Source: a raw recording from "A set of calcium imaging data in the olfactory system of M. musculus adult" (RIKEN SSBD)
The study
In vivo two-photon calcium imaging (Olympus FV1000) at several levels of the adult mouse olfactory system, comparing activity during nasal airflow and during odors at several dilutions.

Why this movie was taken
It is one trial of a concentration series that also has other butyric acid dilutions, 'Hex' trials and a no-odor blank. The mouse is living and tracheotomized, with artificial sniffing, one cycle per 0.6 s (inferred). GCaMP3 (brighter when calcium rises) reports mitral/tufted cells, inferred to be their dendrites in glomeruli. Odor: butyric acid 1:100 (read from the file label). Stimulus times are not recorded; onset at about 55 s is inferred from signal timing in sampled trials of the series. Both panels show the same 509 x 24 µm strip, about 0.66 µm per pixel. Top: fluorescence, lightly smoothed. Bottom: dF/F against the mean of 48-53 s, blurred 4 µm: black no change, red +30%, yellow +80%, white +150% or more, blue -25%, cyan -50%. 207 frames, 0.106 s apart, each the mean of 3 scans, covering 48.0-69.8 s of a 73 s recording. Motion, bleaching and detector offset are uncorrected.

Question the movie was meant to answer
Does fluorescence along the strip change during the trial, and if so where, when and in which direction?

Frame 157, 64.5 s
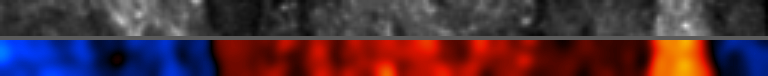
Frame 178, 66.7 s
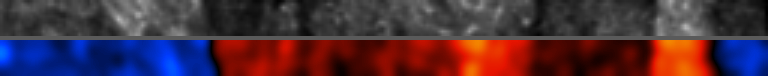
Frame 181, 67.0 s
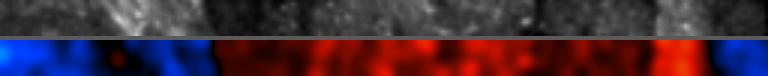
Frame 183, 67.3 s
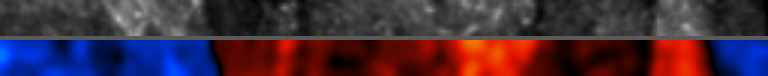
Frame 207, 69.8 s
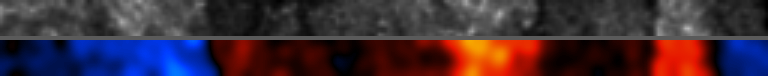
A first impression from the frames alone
A glomerulus that faded during odor revives after the probable odor end, with growing sniff-locked peaks. The far-side tufts responded first and most strongly (about +138% at 55.7 s), sagged to about +24% by 60.8 s, then from about 65 s brightened once per sniff, with peaks growing from about +22% to +51% at 69.8 s. At rest they barely cycled. The revived zone is close to the zone that was hottest at 55.2-56.0 s, and the near side fades to baseline meanwhile. A response that grows while the odor should be clearing is not simple decay. Inferred causes are recovery from sensory adaptation or depolarization block as residual odor thins, release from presynaptic or periglomerular inhibition, or airflow drive unmasked by odor history. The notes report the same revival at two weaker dilutions.

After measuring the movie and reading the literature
A smell glomerulus revives seconds after odor ends
In one mouse, in all three butyric acid trials opened, one patch of olfactory-bulb dendrites fired at odor onset, faded while the odor was probably still on, and then pulsed again with each sniff a few seconds after the odor had probably ended; why it does so is untested.

The decisive tests (odor trace, stimulus times, stopped sniffing, sensory-axon imaging, repeats) cannot be run here, so the cause is untested. What is seen is solid.

The movie shows mitral/tufted dendrites in several glomeruli during artificial sniffing at 1.67 Hz. The far part of the middle territory behaves as its own unit: Hex drives it but not its near neighbour. With butyric acid 1:100 it reaches a mean of +108% in the first 1.2 s, fades to 38% by 59 s, sits near 21% at 64.5 s, then brightens once per sniff, peaks growing from 22% to 46%. The swing grows from about 7% to 21%, versus 2.7% at rest. The dendrites that revive are those that fired first, not those that stayed lit, and revival maps agree across trials (frames).

It occurs in 3 of 3 butyric trials, 0 of 1 blank, and weakly in the one Hex trial. Of 8 zones measured, only this one clearly does so in butyric trials. All come from one mouse, one trial each. Odor end at about 61.5 s is inferred.

Could processing make it? Averaging three scans and blurring 4 um cannot create a growing 0.6 s rhythm, and one fixed baseline per pixel cannot make one zone rise while its neighbours fall. The change is also in the gray panel. The strip is narrow, so unimaged neighbours may matter, and the clip ends before the strong-dilution revivals peak. Depth drift was not measured directly.

My leading account, at 45%, is leftover odor thinning until an overdriven glomerulus can follow sniffs again. For it: the low point comes earlier for weaker odor (63.8, 64.3, 64.5-65.1 s), the 1:2700 revival crests and declines, and Hex drives the same zone strongly without this fade. Against it: the start of strong cycling is not in dilution order (1:300 precedes 1:2700); the revived phase lags the odor phase by 193-279 ms but lies within about 0.1 s of the resting airflow phase, so unmasked airflow drive fits too; and in Hex another zone dips and returns after odor without having collapsed. The right stripe stays active longest at the strongest dilution. Release from the near neighbour alone is weakened, since at 1:2700 that neighbour is still at 45%.

The source paper was not found. The nearest paper opened, PMC13066794, reports persistent post-odor activity in mitral/tufted glomeruli, but anticorrelated with the odor response. PMC11908152 shows rise-then-fall concentration curves that would predict a revival. What remains new is the sniff-locked return of an initially excited glomerulus: a new case of a known kind.

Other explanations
Release from lateral or periglomerular inhibition, about 22%. For: far rises as near falls in 2 of 3 trials; the Hex dip and return also fits recovery from post-odor inhibition. Against: at 1:2700 it starts with near at 45%, versus 19-23% in the others; unimaged neighbours and intraglomerular inhibition are not excluded.
Airflow drive unmasked or enhanced by odor history, about 20%. For: revived phase within about 0.1 s of rest phase in 3 of 3. Against: rest swing only 2-5% versus 13-23% revived; the airflow-cycling left glomerulus is instead suppressed afterwards; the 1:2700 decline fits either.
Active OFF or rebound response, about 10%. For: Hex dip and return. Against: starts 2-3.5 s after the probable end, in an odor-excited glomerulus.
Second odor pulse or valve event, about 2%: no synchronous step in other zones.
Motion, focus, bleaching, display, about 1%: measurements above; z drift was not measured directly.

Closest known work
Nearest opened: PMC13066794 (passages), two-photon mouse mitral/tufted glomeruli with persistent post-odor activity. Same: glomerular activity seconds after odor, rebound mentioned. Differs: OFF patterns anticorrelated with ON, awake mice, fixed concentrations, concentration scaling listed as untested. Left as new: return, after fading, of the glomerulus that was excited first, in sniff-locked pulses, in 3 butyric dilutions.
PMC11908152 (passages): nearly half of mitral/tufted glomeruli rise then fall with concentration; would predict a revival as odor thins. Static concentrations; none in the passages read.
PMC3578271 (passages): juxtaglomerular OFF cells; other cell type, at offset.
PMC6397952 (passages): mitral/tufted responses to concentration decrements, by sniff, in spikes.
PMC4672005 (passages): later responses at lower concentration.
PMC5517565 (passages): input versus output concentration curves; no revival in passages read.
PMC5719977 (passage opened; abstract): adaptation to continuous odor.
PMC4585128 (abstract only): habituation reflects reduced peripheral input.
PMC3761593, odor afterimage: could not be opened, and may be closer.

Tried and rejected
Lateral motion; saturation, repeated frames; blank (swing slope 0.3, p=0.16); indicator ceiling or general fatigue (Hex); a fixed near-side inhibition threshold (fails at 1:2700). My own claims that sniff phase favours residual odor and that onset is strictly dilution-ordered were narrowed after a check. The gray panel gives larger amplitudes because its black level is unknown.

